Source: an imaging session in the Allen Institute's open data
# Inhibitory neurons in visual cortex keep reporting a still picture

A picture that stops changing is expected to fade from the cortex. In this mouse, the inhibitory neurons of primary visual cortex kept reporting it. More than a minute after motionless stripes appeared, one second of their activity still identified the picture almost without error. A rewarded change of picture typically brought a brief burst, then a fall. Activity then climbed back over about 40 seconds as the animal grew restless.

These neurons also knew more than the angle of the stripes. Two versions of a horizontal grating engaged largely different sets of cells. The two vertical versions were much harder to tell apart, and under them activity passed from one group of cells to another while the screen stayed the same. One untested explanation is that inhibition here reports where the bars fall on the retina, and that the eyes were moving sideways.

## The circuit and the task

Inhibitory neurons release GABA and control how strongly, and when, their neighbours fire. Parvalbumin cells mainly inhibit cell bodies, somatostatin cells inhibit dendrites, and VIP cells inhibit other inhibitory cells. Further types in layer 1 act on the tips of pyramidal dendrites. Most respond to gratings with rather low orientation selectivity, and they differ in how they follow the animal's state (Bugeon et al., 2022, Nature).

This six-month-old male carried the calcium indicator jGCaMP8s in all these classes, which cannot be told apart here. Eight planes, each 400 µm wide and between 52 and 307 µm deep, were imaged about 11 times a second for an hour. They run from layer 1 to roughly the bottom of layer 2/3 and yielded 602 active neurons, after likely duplicates were removed. Activity is given as percent fluorescence above each cell's baseline, and differences as percentage points.

The mouse was at the first stage of a change-detection task, in which a static grating fills the screen and a lick just after it rotates earns water (Garrett et al., 2020, eLife). There were four gratings, and every change was a quarter turn. I call them vertical A and B (0° and 180°) and horizontal A and B (90° and 270°). A half turn keeps the orientation but can swap the light and dark bars. Both that swap and the names vertical and horizontal are assumptions, because the images were not available.

The mouse was accurate but impatient. After five free rewards it caught 75 of 76 changes, with a median reaction time of 0.30 s. Its habitual licking would have produced a response within half a second only about 45% of the time. It also licked prematurely about every 3 s, which postponed the next change. As a result, the 82 presentations lasted from 7 to 148 s, with a median of 32 s. The animal's impatience thus produced a test of prolonged viewing.

## Most inhibitory neurons report the grating for as long as it lasts

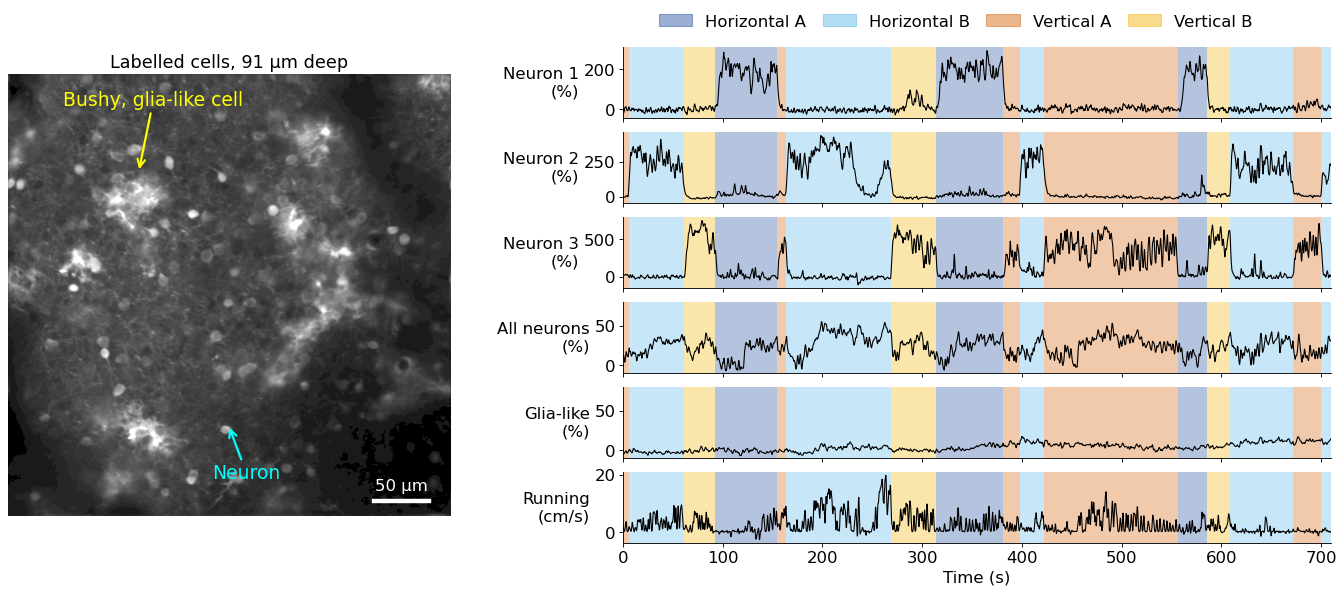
The traces on the right show three of the most selective neurons over twelve minutes, with colour marking the grating on the screen. Each switches on with its preferred picture and holds a plateau several times its resting brightness, often for a minute or more. The first responds to horizontal A and ignores horizontal B. The second does the reverse, and the third accepts either vertical grating.

Weaker versions of this behaviour were the rule. From 5 s after a change onward, 482 of the 602 neurons (80%) distinguished the gratings more than shuffled labels allowed, after accounting for running, licking and slow drift. In 88 of them, the grating explained over half of the remaining variation between presentations. Selective cells made up 66% of neurons down to 130 µm and 86% below that. They were more common than selective signals in the surrounding mesh of axons and dendrites, the neuropil (40%).

One second of population activity identified the grating in held-out presentations 95% of the time, against 25% by chance. Accuracy was 90% between 2 and 10 s after a change and 99% beyond the first minute. The code also lasted through the session: patterns from the first half hour identified 86% of seconds in the second.

These cells probably inherit a sustained drive from local excitatory neurons, with small eye movements refreshing the retinal image. Excitatory cells were not recorded, so that source is an inference. Whatever supplies it, lasting inhibitory activity in this cortex is specific to the picture.

## Inhibition builds while the mouse waits

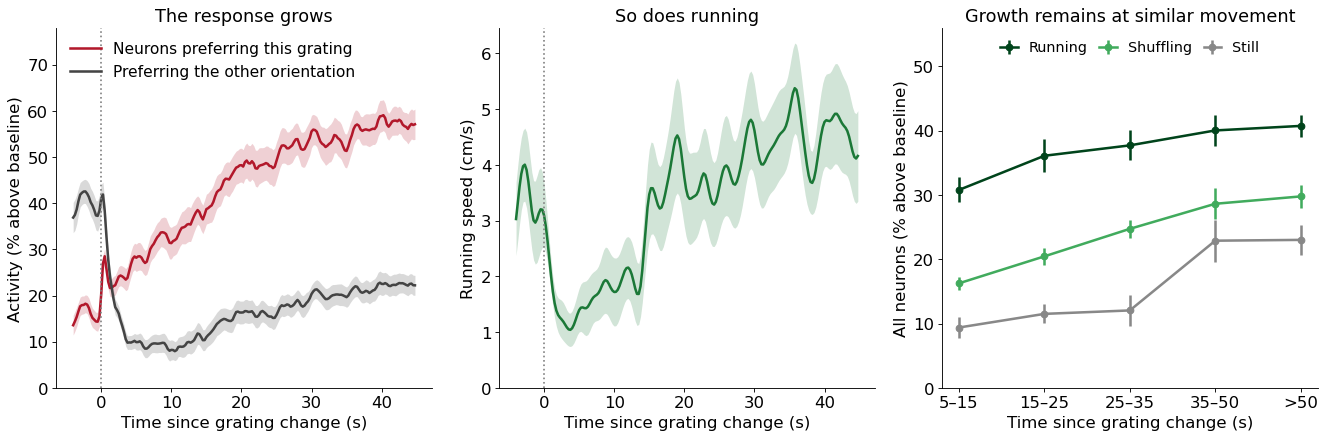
In the 33 presentations that lasted at least 45 s, mean activity rose from 16% at 5–15 s to 34% at 35–45 s, then levelled off. This was largely a recovery, since activity averaged 28% just before a change. It rose in 27 of the 33, and by a similar amount in both halves of the session. Among single neurons, 362 (60%) climbed reliably and only 21 (3%) declined.

Neurons that preferred the grating on the screen, judged from other presentations, went from 33% to 57%. Neurons that preferred the other orientation went from 10% to 22% (left panel). The gap between the groups widened in 28 of the 33 presentations, although their ratio shrank. The signal therefore became larger without becoming more sharply tuned. The climb fell steadily from 28 points in the shallowest plane to 8 in the deepest, partly because shallow cells fluctuated more in general.

Much of it reflects the animal's state. The mouse slowed to drink and then grew restless, its mean speed rising from 1.9 to 4.6 cm/s (middle panel). The cells that climbed most were those that followed running most closely (rank correlation 0.79). In the six long presentations in which movement decreased, there was on average no climb.

Yet wheel movement is not the whole explanation. Accounting for ongoing movement and licking left 9 of the 17 points (95% interval 7 to 13), and activity rose with time at every level of movement (right panel). In 17 presentations the mouse was nearly still both early and after 30 s. Activity in those still moments rose from 9% to 22%, and did so in 15 of the 17. This remainder may be an after-effect of drinking, since time from a change was also time from water.

Running is known to raise the activity of VIP, somatostatin and parvalbumin cells during visual stimulation (Pakan et al., 2016, eLife). My guess is that a slow return of arousal after each reward drives both the running and the climb. Neuromodulatory and feedback fibres are dense near the surface, which would suit the depth profile. No pupil measurement was available to test this. The climb need not be a timer, and a rising gain may well conceal ordinary adaptation underneath.

## Horizontal stripes give two distinct patterns, vertical stripes a wandering one

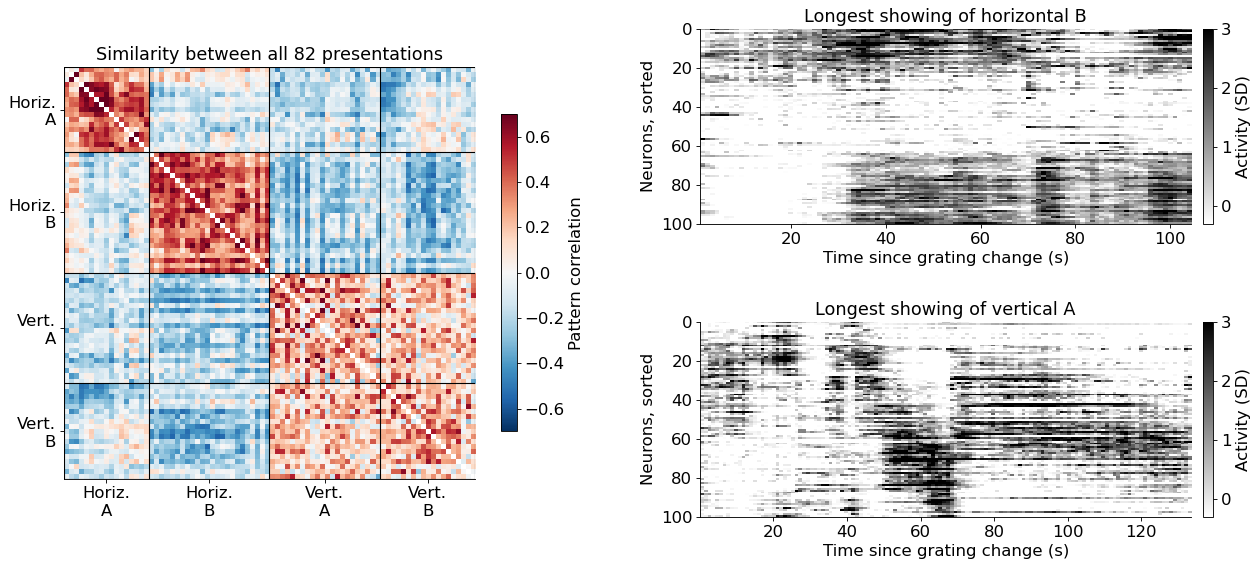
The left panel compares the pattern of activity across neurons between every pair of presentations, with the shared rise and fall removed. Repeats of the same horizontal grating resembled each other, with a correlation of about 0.40. Horizontal A and B did not (−0.08), despite having the same orientation. In all, 285 neurons (47%) distinguished them, and two thirds of those preferred B.

Only 17 neurons (3%) distinguished the two vertical gratings. Repeats of the same vertical grating correlated at about 0.23, hardly more than vertical A did with vertical B (0.18). Small differences were still present, since the whole population named a vertical grating correctly in 89% of seconds, compared with 99% for a horizontal one.

The right panels show two single long presentations. Each contains the 100 neurons that contributed most to the main variations under that orientation, chosen and ordered using other presentations. Under the horizontal grating, cells waxed and waned without replacing one another. Under the vertical grating, one group was active for a while and then gave way, sometimes abruptly, to another.

Across the 36 presentations lasting at least 35 s, the difference was one of degree. Under either orientation, a departure from the grating's average pattern lost half its resemblance to itself in about 10–15 s. But the dominant patterns changed about twice as much, in variance, over 20 s of vertical stripes. Horizontal patterns drifted around two well-separated averages, whereas vertical ones ranged over shared ground. The vertical fluctuations were several times weaker under horizontal stripes, although the mouse moved about equally under both. They are therefore unlikely to be general arousal or brain motion.

Eye movements offer one explanation. Head-fixed mice shift their gaze mainly horizontally, by about 10–20° (Meyer et al., 2020, Current Biology). A sideways shift slides the eye along horizontal bars and leaves the retinal image nearly unchanged. The same shift carries it across vertical bars, replacing light with dark. Neurons sensitive to bar position would then keep the horizontal pair separate, mix up the vertical pair, and exchange activity whenever gaze moved.

This remains a hypothesis, because eye position was not available. Summed over all neurons, change within a presentation was only 10–25% greater under vertical stripes, and not reliably so on every measure. The state at the end of one vertical grating did not reliably predict the state at the start of the next, as it should if gaze stayed put in between. It is also possible that the vertical pair simply differed less on the screen, although that would not explain the wandering.

## A change excites the deepest cells most, then activity falls

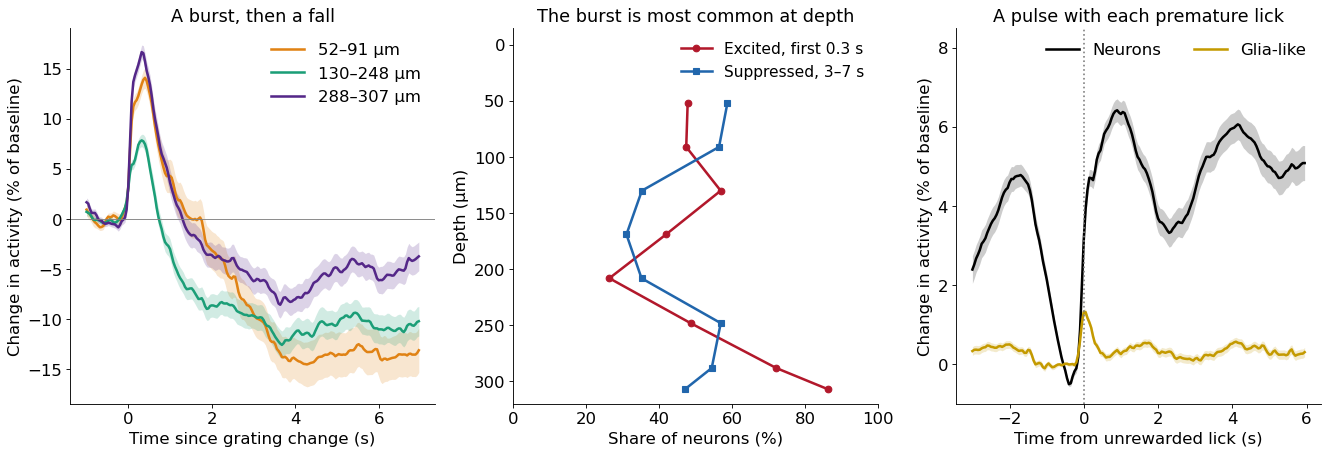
Within 0.3 s of a rewarded change, 298 neurons (50%) were excited and 29 (5%) were suppressed. The population rose on 78 of 80 such changes, and about equally for all four gratings. It peaked 11 points above its previous level at 0.35 s (the left panel splits this by depth).

Recruitment was uneven through the cortex (middle panel). The burst involved 48% of neurons in the top two planes, just 26% at 208 µm, and then 72% at 288 µm and 86% at 307 µm. The neuropil burst too, so some of this could be borrowed light. Subtracting the neuropil in full lowered the overall share to 37% but preserved the profile, with 20% at 208 µm and 71% at 307 µm. The deep peak would fit fast feedforward drive to parvalbumin cells near layer 4, though their identity is a guess.

The cells followed a loose but repeatable order. The middle 80% of responders reached half their peak within a span of 0.2 s, and their ranking correlated at 0.46 between alternate trials. No orderly wave crossed the layers, but the shallowest cells peaked last, at about 0.48 s compared with 0.33–0.40 s elsewhere. Absolute latencies are uncertain by about one imaging frame.

By 1 s the population had dropped below its earlier level, and by 3.7 s it was 12 points lower. Between 3 and 7 s, 279 neurons (46%) were suppressed and 57 (9%) were elevated. Of the cells that had burst, 125 went on to be suppressed. Reward is known to excite most VIP cells across the cortex during early learning (Szadai et al., 2022, eLife). In this mixed inhibitory population, the lasting sequel to reward was mostly a decrease.

The fall probably reflects the mouse stopping to drink, since even cells indifferent to orientation fell by 12 points. When the mouse was already still before the change, the fall was only 4 points and not reliable. The single missed change, on which the mouse sped up and got no water, produced a burst but no fall. That suggests a visual burst and a behavioural fall, but one trial cannot establish it.

## Premature licks come with a pulse of inhibition

The mouse's impatience left its own rhythm in the circuit (right panel above). Around 867 unrewarded bouts of licking, with nothing changing on the screen, activity dipped in the preceding pause and then rose 6 points from that trough. It followed the roughly 3 s cycle of the licks. In all, 508 neurons (84%) rose and 32 (5%) fell, and the pulse was of similar size at every depth.

Cells with a large burst at real changes tended to have a large pulse at false alarms (rank correlation about 0.4). The pulse also depended on the picture. Neurons preferring vertical stripes gained 8 points when vertical stripes were showing and 3 points otherwise. Neurons preferring horizontal stripes gained 6–7 points under either orientation.

The pulse had two parts. A quick rise came with the lick itself, and reached 5 points in the first 0.3 s even in the 50 bouts with almost no wheel movement (3 points with the neuropil fully subtracted). The slower part depended on the lurch on the wheel that usually accompanied a lick: in those quiet bouts, only 2 points remained over the following second. Each attempt seems to be a whole-body act. If it also jogs the eyes sideways, that would explain the extra response to vertical stripes.

## Neighbours are no more alike than distant cells

With the average response to each grating removed, two neurons in one plane correlated at 0.17 when 15–40 µm apart and 0.18 when more than 250 µm apart. Pairs in different planes correlated at 0.16 at both distances. Grating preferences were just as evenly mixed, with a similarity below 0.1 for both near and far pairs.

Two weak gradients remained. Once running and the population-wide signal were removed, correlation fell from 0.03 within a plane to −0.02 across 170 µm or more of depth. And among cells separating the horizontal pair, the share preferring B fell from 71% on one side of the field to 54% on the other, perhaps a trace of the map of visual space.

The shared state signal thus covers the whole 400 µm field, as a diffuse modulatory input would. Picture preference varies from one cell to the next. That hints at selective inputs, although intermingled cell types would also make neighbours differ.

## Bushy cells carry the indicator but barely follow the task

The tissue held one more surprise, visible on the left of the first figure. Among the round neurons lay bright, bushy cells roughly 50 µm across, shaped like astrocytes. This mouse line is meant to label inhibitory neurons. Of 1,025 outlined structures, 208 shared one slow time course and lay mostly on these bushes, often several to a bush. About three quarters were in the upper four planes. They are excluded from all the neuronal counts above.

Picked out by that slow course, they are quiet partly by definition, with fluctuations under a minute of about 4%, against 25% in neurons. Almost none distinguished the gratings, and as a group they did not climb during the wait. This makes it unlikely that blood flow or brain motion produced the slow neuronal effects. They rose by 2–3 points at a grating change and about 1 at a premature lick, probably through light from the neuropil. They also brightened by about 30% between the middle and the end of the hour, but so did the resting level of neurons, so that drift may be optical.

Their stillness is itself odd, because astrocytes in visual cortex normally respond to arousal and noradrenaline (Reitman et al., 2023, Nature Neuroscience). At 11 clear starts of running, neurons rose by 24 points and the bushy cells by less than 2. A few showed isolated slow swells of fluorescence. They may be glia whose precursors briefly switched on the genetic label, perhaps holding an indicator that is nearly saturated. Only staining could settle what they are.

## What this session suggests

In this one mouse, inhibition in upper visual cortex combined a lasting, cell-specific description of the picture with a shared level that fell after reward and recovered during the wait. One session cannot show whether learning created either feature, and calcium in inhibitory cell bodies does not reveal their effect on their targets. The sharpest prediction concerns the eyes: under vertical stripes, each abrupt handover between groups of inhibitory neurons should coincide with a sideways shift of gaze.

